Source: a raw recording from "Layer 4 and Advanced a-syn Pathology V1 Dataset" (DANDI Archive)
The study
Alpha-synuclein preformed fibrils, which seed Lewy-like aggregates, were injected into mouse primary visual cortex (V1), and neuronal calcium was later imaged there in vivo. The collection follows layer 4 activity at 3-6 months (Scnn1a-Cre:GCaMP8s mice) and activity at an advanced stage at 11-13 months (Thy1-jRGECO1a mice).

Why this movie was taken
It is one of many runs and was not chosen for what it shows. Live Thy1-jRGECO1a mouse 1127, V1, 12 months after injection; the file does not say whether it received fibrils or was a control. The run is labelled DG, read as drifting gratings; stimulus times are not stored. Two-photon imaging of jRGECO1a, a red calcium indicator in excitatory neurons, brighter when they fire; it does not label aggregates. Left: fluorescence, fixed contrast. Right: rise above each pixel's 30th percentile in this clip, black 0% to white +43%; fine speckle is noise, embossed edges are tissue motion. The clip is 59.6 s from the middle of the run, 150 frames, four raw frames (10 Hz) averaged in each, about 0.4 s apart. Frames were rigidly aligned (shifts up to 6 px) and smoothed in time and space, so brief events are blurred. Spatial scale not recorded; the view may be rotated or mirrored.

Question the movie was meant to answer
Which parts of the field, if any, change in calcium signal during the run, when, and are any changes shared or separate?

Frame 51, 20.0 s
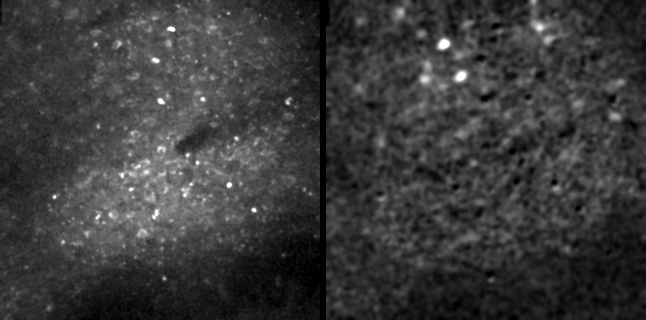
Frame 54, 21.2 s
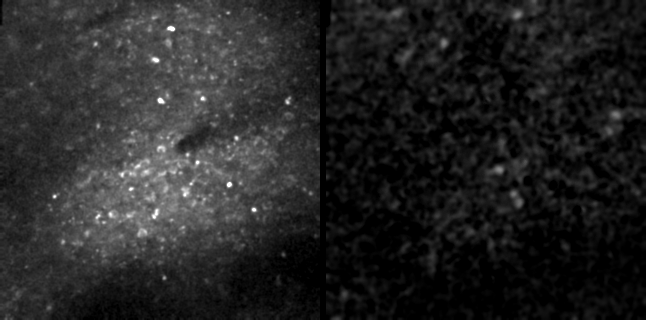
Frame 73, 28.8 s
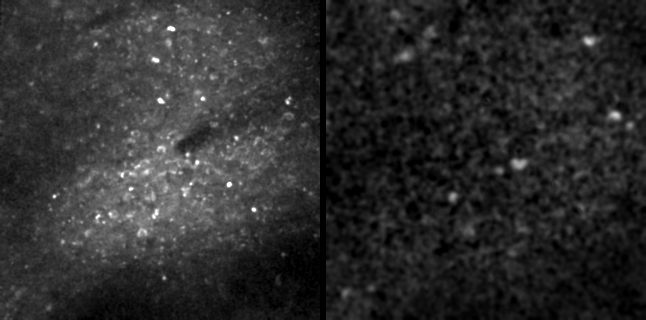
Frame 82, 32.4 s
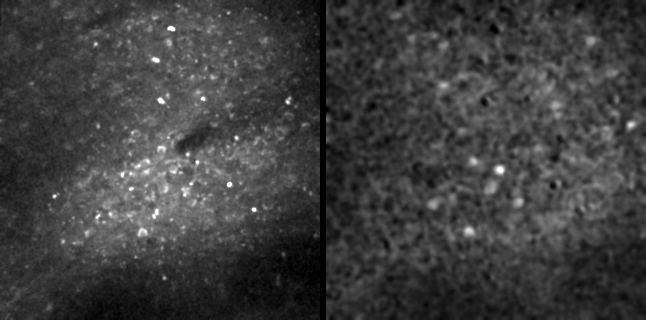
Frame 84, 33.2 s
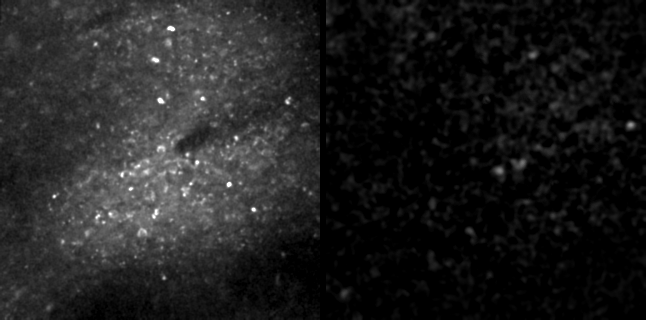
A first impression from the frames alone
Two distant co-active groups may recur in the same order 12 s apart. Frames: at 16.8 s the notched site below the vessel, a distant upper-edge site and the ring-like cell beyond the vessel are bright together, and the same three return at 28.8 s. The first two also pair at 25.2 s. The next shared rise each time (20.4 and 32.4 s) instead recruits the neighbour below the vessel with the same second band site. The notes follow these cells singly, not as groups. Knowledge: V1 cells with similar tuning can be far apart and co-fire to one grating. Inference: each group may share tuning, with the same stimulus pair shown twice. Internally linked assemblies are an alternative. Two repeats could be chance, and the upper-edge site stays faint at 32.4 s.

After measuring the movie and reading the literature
Two-group sequence repeats once, cause undecided
Two small sets of nerve cells light up one after the other and do so again 12 seconds later, but this happens only once more, on the experiment's regular 4-second beat, and tests disagree on whether the same pictures returned or it was coincidence.

Two limits first. Whether the two passes share a stimulus cannot be tested directly, because stimulus times are not stored, and the ordered pass is seen in only 2 of 14 consecutive cycle pairs in one movie.

The events are real. Three sites, just under the vessel (A1), near the upper edge (A2) and beyond the vessel (A3), brighten together near frames 43 and 73; two below the vessel (B1, B2) brighten near 52 and 82. They are compact, survive local background subtraction and are not registration errors. Frame averaging is too short to make a 4 s order, but the excerpt hides most of the run.

The field brightens every 4.0 s. This rhythm scales with tissue brightness, is clear in two of four other grating runs and is absent from the spontaneous run, so I infer a stimulus cycle; the 12 s interval is three cycles. Over five cycles the order is A, B, A, A, B. A3 also rises in both B cycles, and B1 in both A cycles. A1 follows the cycle; A2 does not, and shares a slow wave with A3; B1 and B2 correlate mostly within cycles. A1-A2 and B1-B2 correlations vanish without the chosen events.

Coincidence is a serious possibility. Rolling the cycles of 80 sites makes at least one two-group repeat of 3+2 cells in about three quarters of trials, though one of 3+3 cells at this exact lag in only 11%. Five other movies show no excess. Against coincidence, the directed order score gives p = 0.004, or 0.038 allowing seven lags, on sites picked for that order; a wider search is borderline (p = 0.056 or 0.13).

If one pair of gratings came twice, other cells should repeat. The 75 other sites are more alike than chance in both key pairs on raw windows (p 0.002 or less) and after subtracting troughs on both sides (p = 0.03 and 0.005). Smooth detrending weakens this (0.077, 0.105), and preceding-trough subtraction removes it (0.77, 0.43). Cycles 42 and 62 are as alike on raw windows. A repeated stimulus is thus a live rival, at about 38% against 50% for coincidence.

Either is ordinary for V1. Recurring co-active groups under gratings are well described (PMC11015011). I found no source paper, and the mouse's treatment is unknown, so nothing here bears on synuclein. Stimulus times and the full run would decide.

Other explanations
1. Same stimulus pair shown twice to co-tuned cells (first reader), about 38%. The needed test, agreement with stimulus direction, cannot be run. Substitute: do the 75 other sites repeat? FOR: raw peak-window similarity is 0.25 (42/72) and 0.20 (52/82), p 0.002 or less against cycle rolls (7 in 1000 for 52/82 in a first run). With troughs on both sides subtracted it stays 0.12 (p 0.03) and 0.18 (p 0.005). In trough windows alone it is 0.07 and 0.04 (p 0.067, 0.085). AGAINST: raw similarity for 42/62 is as high (0.28), and 8 of 105 pairs reach p < 0.01. Smooth detrending gives p 0.077 and 0.105; a running median 0.33 and 0.042; subtracting only the preceding trough gives -0.15 and -0.04 (p 0.77, 0.43). So the answer depends on baseline choice. Injection power in the preceding-trough version: 10 of 75 cells at 12% dF/F found in 78% of tries, 3 cells at 20% in 39%, so a sparse repeat could be missed.
2. Internally linked assemblies firing in order, about 10%. For: far pairs with r > 0.4 are commoner than chance in all six movies (spontaneous run 9.0% vs 0.25%). Against: order not kept after 62, A1-A3 weak, A1-A2 and B1-B2 rest on the chosen events. Causal linkage is untested.
3. Motion, display, averaging or neuropil artefact, about 2%. For: frame-wide rises, clipping. Against: compact local-background-subtracted rises in the left panel, residual shift <0.4 px.

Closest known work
Nearest: PMC11015011 (opened, passages): ensembles of co-active mouse V1 layer 2/3 cells, including cells tuned to different orientations, respond to random repeats of eight grating directions. Same: scattered co-active cells under gratings. Differs: known stimulus times, five-minute sessions, 12 mice. What would be left as new is only a preferred order of two groups, seen here twice and not established.
PMC8376248 (opened, passages): V1 ensembles in spontaneous and grating-evoked activity; single-orientation 2 s gratings, tracked over weeks; no ordered pair of groups in the passages read.
PMC8643497 (opened, passages): striatal fibril seeding raises pairwise correlation in S1 during whisking, not when stationary. Differs: area, seeding site, GCaMP6s, known controls.
PMC6181368 (opened, passages): Thy1-jRGECO1a V1 cells respond to eight grating directions; known timing, no ensembles in the passages read.
PMC4974656 (opened, passages): V1 tuning is locally clustered (length constant about 38 um) but diverse.
PMC4040453 (abstract only): V1 response variability can hamper decoding.

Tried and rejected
My own earlier conclusion that the other cells give no sign of a repeat: withdrawn, because it rested on one noisy baseline. Reading 12 s as a special period: it is three 4 s cycles. Lag structure from a repeating stimulus list: no convincing lag in any grating run. Stray monitor light as the clock: a uniform additive offset is disfavoured, as amplitude scales with brightness (0.59 in the darkest fifth, 1.44 in the brightest), though some offset is possible. Tracking the cells in other runs: fields differ. Right-panel values as amplitudes: clipped.

